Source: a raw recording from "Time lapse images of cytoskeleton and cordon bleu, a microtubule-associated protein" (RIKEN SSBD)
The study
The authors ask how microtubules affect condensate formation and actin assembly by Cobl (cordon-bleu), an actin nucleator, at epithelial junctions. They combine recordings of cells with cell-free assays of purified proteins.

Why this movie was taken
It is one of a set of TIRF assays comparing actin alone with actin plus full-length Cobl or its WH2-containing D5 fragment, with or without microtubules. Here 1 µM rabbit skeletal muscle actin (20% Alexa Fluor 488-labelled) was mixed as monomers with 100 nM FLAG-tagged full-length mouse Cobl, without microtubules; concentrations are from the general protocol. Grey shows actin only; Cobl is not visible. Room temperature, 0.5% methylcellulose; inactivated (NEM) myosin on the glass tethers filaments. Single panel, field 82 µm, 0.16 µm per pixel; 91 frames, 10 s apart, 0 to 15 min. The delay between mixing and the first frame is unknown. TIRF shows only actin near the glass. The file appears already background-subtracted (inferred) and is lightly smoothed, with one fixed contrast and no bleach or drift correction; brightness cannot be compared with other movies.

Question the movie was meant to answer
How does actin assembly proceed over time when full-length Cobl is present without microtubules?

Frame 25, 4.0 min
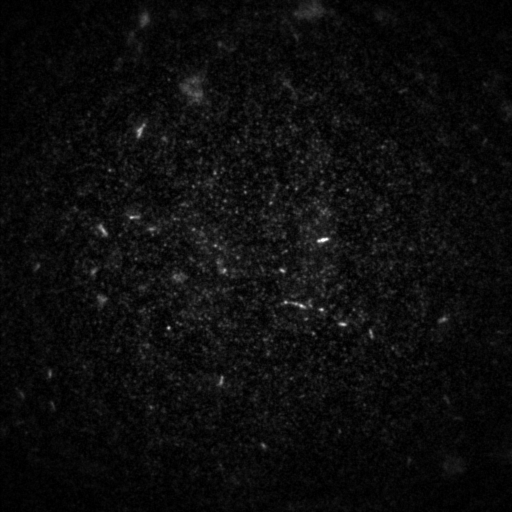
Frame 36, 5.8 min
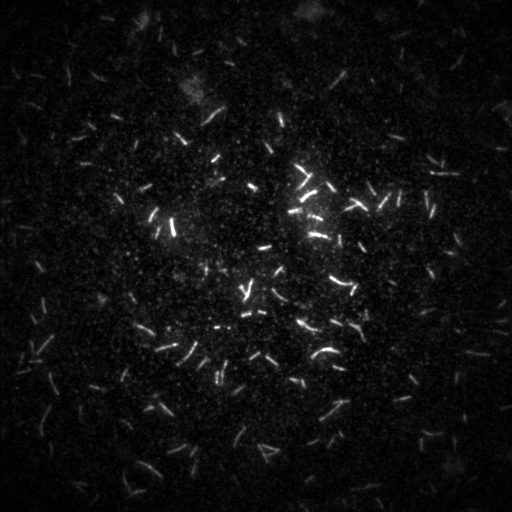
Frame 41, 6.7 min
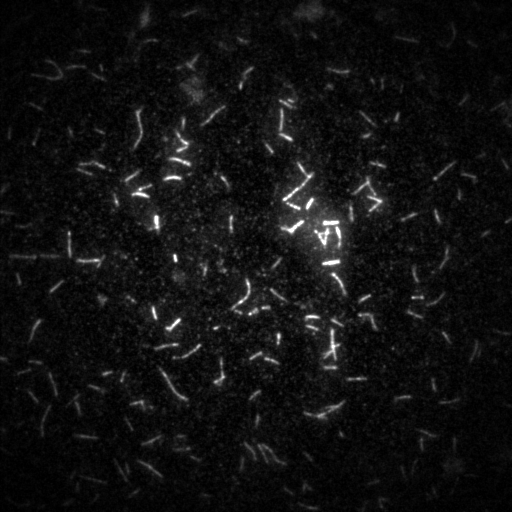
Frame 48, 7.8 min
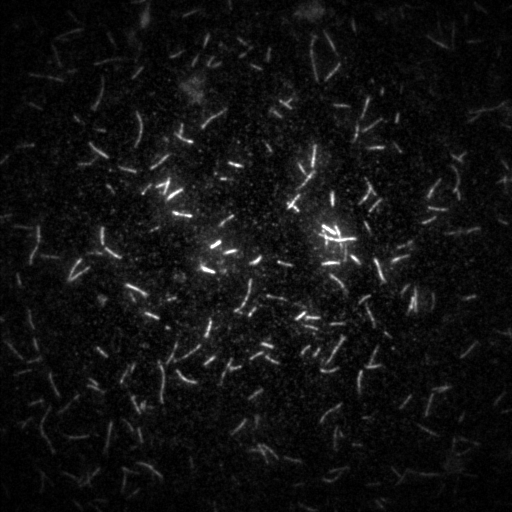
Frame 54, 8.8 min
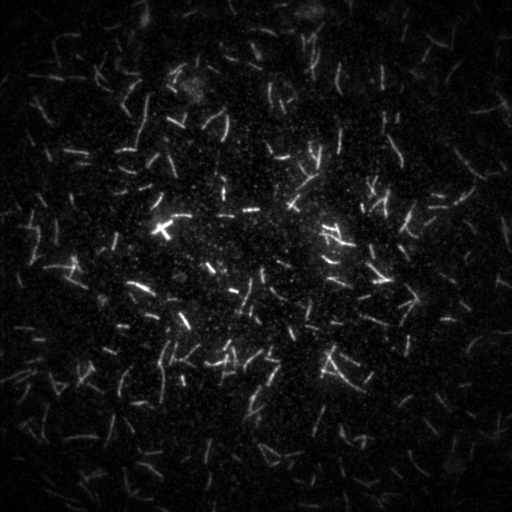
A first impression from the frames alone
Lengths of new arrivals grow slowly, as if actin in solution elongates at about a quarter to a third of the expected rate. Freshly landed bright rods give a rough clock for growth in solution, independent of stalled ends on the glass. By eye, the longer straight new rods are about 1.4 µm at 3.3 min, 2.8 µm at 5.8 min, 3 µm at 8.5 min, about 5 µm at 11.5 min and about 6 µm at 14.8 min. That is roughly 0.4 to 0.5 µm per minute, against the 1.5 µm per minute predicted for 1 µM actin. Rods of only about 2 µm still arrive at 14.3 min. Inference: the slow growth may not be only a glass artefact. Continuous late nucleation, severing, slower barbed ends, Cobl holding monomers through its WH2 domains, or monomer depletion could each keep arrivals short. Preferential capture of short filaments is the main alternative.

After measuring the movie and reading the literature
New actin arrivals stay short, Cobl or not
Actin filaments newly appearing at the glass are typically about 2 micrometres long from 5 to 15 minutes in all five movies, including two without Cobl, so Cobl is not needed to explain it, but the movies cannot tell slow growth in solution from a preference for catching short filaments.

Actin filaments that appear suddenly near the glass have grown elsewhere, so the first reader used their length as a clock for growth in solution. The tests that would settle this, lengths in fixed solution samples and a measure of capture preference, cannot be run on these movies.

What is seen is that arrivals are short. With full-length Cobl, the median is 2.08 µm over 5.5-15 min (n=3,487 detections, some repeated), and 3.0% of 1,070 late arrivals exceed 4 µm. Long filaments are undercounted: late frames recover 35% of added 4 µm rods and 19% of 6 µm rods. Correcting for this leaves slopes of 0.05 µm/min for the median and 0.22 for the 98th percentile.

The rise is not steady. From 3 to 5.5 min the 95th percentile climbs 0.85 µm/min; afterwards it is nearly flat at 0.06. A line through the longest rods blends these phases into the reader's 0.4-0.5.

Cobl is not needed. In 2 of 2 actin-alone movies the arrivals are as short or shorter: 1.76 µm (n=338) and 1.90 (n=334), against 2.08 with Cobl. In control 2, 94% of added 4 µm rods are recovered late, yet 5 of 105 arrivals, 4.8%, exceed 4 µm and none exceeds 6.

The shared cause is undecided. Filaments of mixed age growing at 1.5 µm/min, caught without preference, should give 33-52% of arrivals above 4 µm after detection loss; this is far from the data. Either long filaments are strongly under-represented among arrivals, or growth in solution is slow in every condition. A model with 0.3 µm/min fits the late lengths of both Cobl and control 2, close to the reader's rate. It does not explain the plateau or the early rise. Against a simple preference, short rods do not stay longer than long ones, and in controls long ones stay more. TIRF may also show only part of a tilted filament. I put arrival preference or breakage at 40% and generally slow growth at 35%.

Filaments that stay put grow little on the glass: 0.07 µm/min with Cobl (n=74), 0.02 with D5 (n=84), 0.17 with D5 and microtubules (n=53), 0.19 and 0.24 in controls (n=32, 27). The nearest opened paper, PMC4375888, reports that NEM-myosin density strongly raises pausing, which fits slow growth everywhere. A Cobl effect is weak evidence: one movie each, filaments not independent, and no difference for D5 with microtubules.

The source paper was not available; the record reports no such measurement.

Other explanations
1. Slow elongation in solution everywhere (less active actin, label, trace capping), about 35%. For: continuous nucleation at constant rate with 0.3 µm/min predicts a late fraction over 4 µm of 3.3% and median 2.30 in Cobl, against 3.0% and 2.16 observed; in control 2, 4.6% and 2.43 against 4.8% and 2.20. Glass growth in controls is only 0.19-0.24 µm/min. Against: plateau and early Cobl rise; the model assumed a start at 2.5 min and 0.8 µm; NEM-myosin can stall glass growth (PMC4375888).
2. Cobl-specific slowing, severing or monomer holding as the cause of short arrivals, about 5%. For: Cobl is reported to nucleate and sever; D5 median is lowest, 1.72 µm. Against: 0 of 2 controls have a longer overall median than Cobl.
3. Monomer depletion alone, about 10%. For: plateau. Against: skeleton length on the Cobl glass rises 484 to 1,784 µm from 5 to 15 min, though capture could do this; sparse controls are short too, but polymer in solution was not measured.
4. Detection or overlap bias as the whole cause, about 5%. For: recall falls with length and crowding; at 9 µm it is 0.06-0.19 late. Against: slopes stay low after reweighting; control 2 recovers 0.94 of 4 µm and 0.56 of 6 µm rods late. Control 1 had no recovery test.
5. Other causes, about 5%.

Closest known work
PMC4375888 (opened) is nearest. Same: labelled actin, TIRF, NEM-myosin tethers. It reports about 9 subunits/s at 1 µM actin and low tether density, and that NEM-myosin density strongly raises pausing. Differs: follows tethered filaments, not length on landing; no Cobl. Left as new: only the description of landing lengths in these five movies.
PMC4506460 (opened): review; Cobl nucleates and severs filaments and helps bound monomers add to barbed ends, citing Husson 2011, which was not available. No landing lengths in the passages read.
PMC5753033 (opened): soluble WAVE1 WH2 at 1:1 to actin slows elongation, WH2-actin adding about fivefold more slowly. Differs: other protein; Cobl here is 0.1 of actin.
PMC10216264 (opened): crowding by PEG, BSA or sucrose and single-filament elongation. Differs: no methylcellulose or landing lengths in the passages read.
PMC4559358 (opened): Cobl regulation by calcium/calmodulin; mentions severing by a human Cobl fragment. No landing lengths in the passages read.

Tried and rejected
First detector demanding a fully empty landing site: missed most bright arrivals on overlay. Second detector with a uniformity test: rejected many bright rods; the test was dropped. Skeleton length in control 1 is unusable because its bright early background passes the threshold (1,575 falls to 1,309 µm). My first explanation, mixed ages plus easier staying of short rods, failed its tests and was narrowed: mixed ages alone predict too many long rods, and short rods do not stay longer. Brightness was not compared between movies. Processing: frames are single exposures as deposited, not a projection or average as far as known; light smoothing adds to very short lengths but cannot shorten 4-6 µm rods. TIRF shows only parts near the glass, so filaments tilted into solution would look short; this could contribute and was not tested.

